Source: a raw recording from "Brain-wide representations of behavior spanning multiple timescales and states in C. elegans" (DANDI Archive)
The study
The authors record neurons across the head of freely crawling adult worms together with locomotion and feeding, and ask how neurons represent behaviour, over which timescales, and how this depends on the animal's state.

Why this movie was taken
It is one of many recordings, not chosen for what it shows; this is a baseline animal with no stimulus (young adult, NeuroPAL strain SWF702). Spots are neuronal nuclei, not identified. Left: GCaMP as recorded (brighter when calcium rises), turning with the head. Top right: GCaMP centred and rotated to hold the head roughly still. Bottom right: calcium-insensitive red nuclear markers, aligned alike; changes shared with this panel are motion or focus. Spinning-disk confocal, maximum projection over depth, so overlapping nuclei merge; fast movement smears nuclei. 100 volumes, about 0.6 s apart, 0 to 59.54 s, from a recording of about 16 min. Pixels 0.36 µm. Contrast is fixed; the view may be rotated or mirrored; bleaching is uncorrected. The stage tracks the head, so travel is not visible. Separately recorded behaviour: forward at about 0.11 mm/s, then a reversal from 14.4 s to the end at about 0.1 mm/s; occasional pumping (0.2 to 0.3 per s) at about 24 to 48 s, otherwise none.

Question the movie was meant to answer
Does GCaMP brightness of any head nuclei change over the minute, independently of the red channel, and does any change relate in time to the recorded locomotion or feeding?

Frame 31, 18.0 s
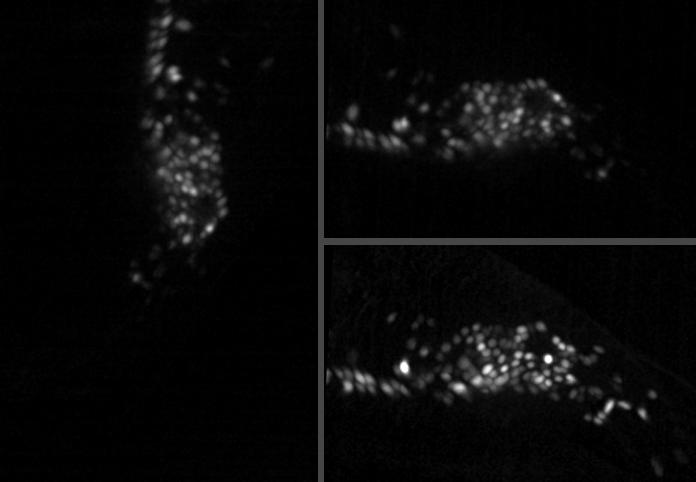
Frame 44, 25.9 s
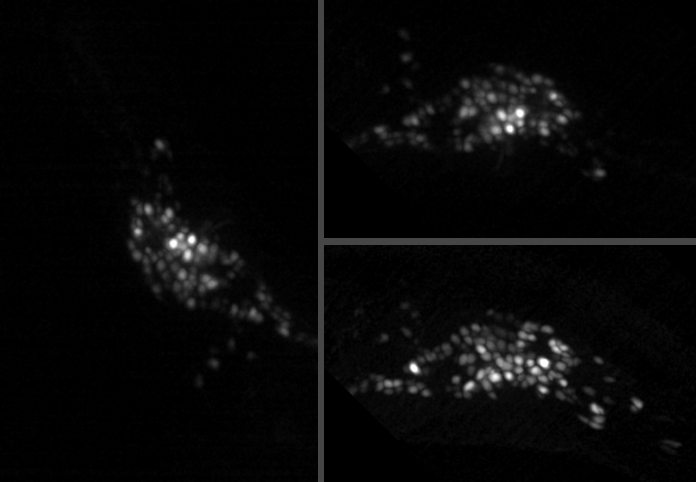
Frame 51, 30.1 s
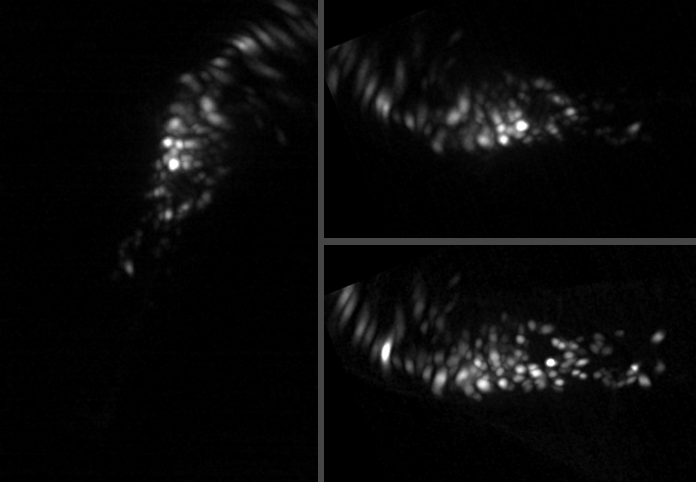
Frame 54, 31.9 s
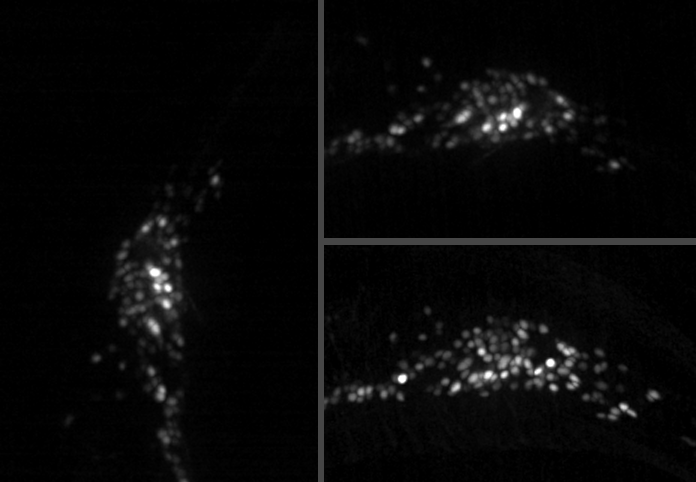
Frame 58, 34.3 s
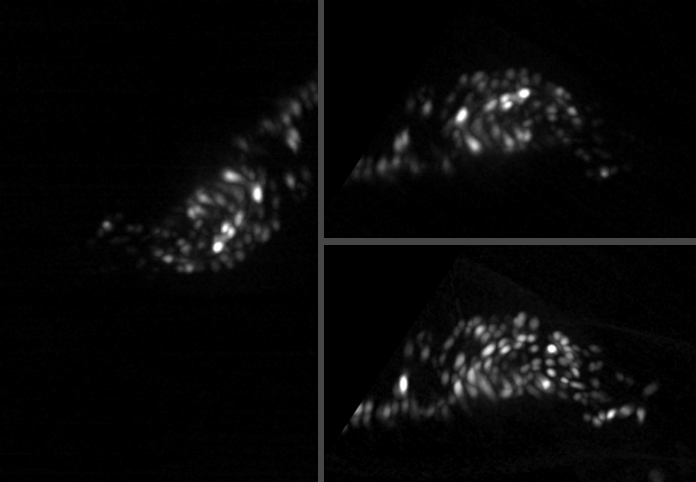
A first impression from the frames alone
A neuron group ramps up about 3 s after reversal begins and stays active for the next 38 s. Seen: GCaMP creeps up from about 18 s, steepens at 20 to 23 s, reaches roughly four times its onset level by 26 s, and stays high through many bends in both directions and for 11 s after pumping ends, while red stays moderate. Known: command neurons such as AVA, AVE and RIM usually rise near reversal onset. Inference: a slow, integrating or persistent signal may be layered on the command switch, perhaps holding the worm in reversal. The group starts before pumping, so feeding cannot have triggered it. The display ceiling hides the true plateau of the front cell from about 29 s.

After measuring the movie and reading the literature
Reversal-linked neurons brighten slowly; most stay bright
In one worm, four nuclei just behind the nerve ring began brightening two to five seconds after a long backward crawl started, and three of the four were still brighter than before at the end of the minute; this most likely reflects the well-known reversal circuit, but the cells were not identified.

What could not be tested comes first. The cells are unidentified, the front cell hits the display ceiling, the reversal outlasts the clip, and the Cell paper could not be opened. Whether these neurons hold the worm in reversal is therefore untested.

What is seen: in this animal's one reversal (from 14.4 s), four of four chosen nuclei just behind the nerve ring brighten. Front goes from 535 to the ceiling, hind 287 to 1139, v1 352 to 1243 and v2 349 to 934, while red in the same bins changes by about 7% or less. Two nuclei outside the four also rose more than 2.5-fold; the median of 35 was 0.89-fold. Fitted onsets are 16.5, 18.0, 19.2 and 19.5 s, all before pumping.

Persistence is only partly as described. At 54-60 s three of four remain above baseline by either method, but v2 is back near baseline, and fixed masks show the other three losing about 40-55% of their peak-bin value. As a fast comparator, the dorsal box drops at 14.1 s, but a single dorsal nucleus fits a slow fall from 10.8 to 18.6 s, so the timing control is imperfect.

Repeats: three of five other movies, four reversals, show a gradual rise. The cleanest are other3 (no stimulus) and other4 before its heat pulse. Other6 is partly confounded by heat, other5 was near the ceiling beforehand, and other2 could not be measured and its candidate did not fade. Two 3-s reversals gave little or no rise. Other3 starts bright with no recorded reversal.

The data handling could contribute. Maximum projection merges overlapping nuclei and left-right pairs; a local maximum can read a brighter neighbour until the cell outshines it, which would delay its apparent onset. Fixed masks do not show an earlier onset (front 394 at 14.4-17 s, 350 at 17-19 s, 713 at 19-21 s), but are noisy. The 60-s excerpt holds one onset and no end. Steady red makes a wholly projection-made rise unlikely.

The most ordinary reading is the reversal circuit, probably including AVA, through a nuclear indicator. The nearest opened paper, PMC8439659, describes identified AVA starting at reversal onset, peaking near its end and decaying slowly. What remains is the 2-5 s delay and staggered order, counted in one reversal; it may be indicator, fit or overlap. The rise is real, persistence is partial, mechanism cannot be told, and novelty is low.

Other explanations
1. Integrating or persistent signal that holds the worm in reversal (first reader). About 15%. For: delayed onset, staggered cells, little rise in two 3-s reversals. Against: nothing here shows it sets duration, and the reversal end is outside the clip. Needed tests (ramp size against time left; silencing) were not run. My earlier statement that the same ramp appears in short reversals is withdrawn.

2. Indicator kinetics and fitting account for the whole delay. Not separable here; about 40% for the delay itself. Different onsets in one movie argue against a uniform lag, but base level, clipping and overlap differ between cells.

3. Motion, focus, roll or bleaching. Under 5% for the rise. Red changes by about 7% between the compared bins, though single bins vary by up to about 20%. More likely for the roughly 6-s ripple.

4. Feeding. Under 3% as trigger: four of four onsets precede pumping, and other4 had no pumping. Contribution to the late ramp, after 24 s, is not excluded.

5. Heat. Irrelevant to the main movie (no stimulus), but confounds other5 and part of other6.

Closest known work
Nearest, passages opened: PMC8439659. Identified AVAL/AVAR in moving whole-brain recordings begin at backward onset, peak around its end, then decay slowly. Same: reversal-locked, sustained, slow decay. Left as new: only the 2-5 s delay and the staggered order, seen in one reversal of one animal.

PMC8570696 (passages opened): RIM is active in reversals and lengthens them; silencing RIM lowers the time AVA is high. Same: a reversal-holding role is already proposed. Differs: behavioural genetics and immobilised imaging.

PMC7014571 (passages opened): AVA rise and high phases mark the reversal command. Differs: command-state analysis including immobilised animals.

PMC13277833 (passages opened): its strain table appears to list SWF702 with NLS-GCaMP7F (run-together text); other neurons integrate aversive stimuli; AIB, AVA or RIM activation evokes reversals but not that lasting state. Differs: stimulus integration.

PMC13661047 (abstract only): an AVA functional cluster.

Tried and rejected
Fixed masks were noisy, so local maxima within 4 px were preferred; the two methods agree on the rise of three cells but disagree on v2 (1.7x against 2.7x) and on how much the others decline. Local-max traces jumped between cells in other3, other5, other6 and other2, so boxes were used for three movies; box and peak choices used late-minus-early difference or the eye, which favours finding a rise. Registration stopped at volume 74-99, so late reversals in other3, other5, other2 and other4 were wholly or partly unmeasured. The posterior nucleus gave an uninformative onset (13.8-23.4 s). A separate slow-rising nucleus in other5 (about 190 to 840) lies outside this cluster and is not counted.

Corrected from the first version: 5 of 5 repeats narrowed to 3 of 5; 'confirmed' lowered; same ramp in short reversals withdrawn; heat confound, fixed-mask decline and unclean comparators added.

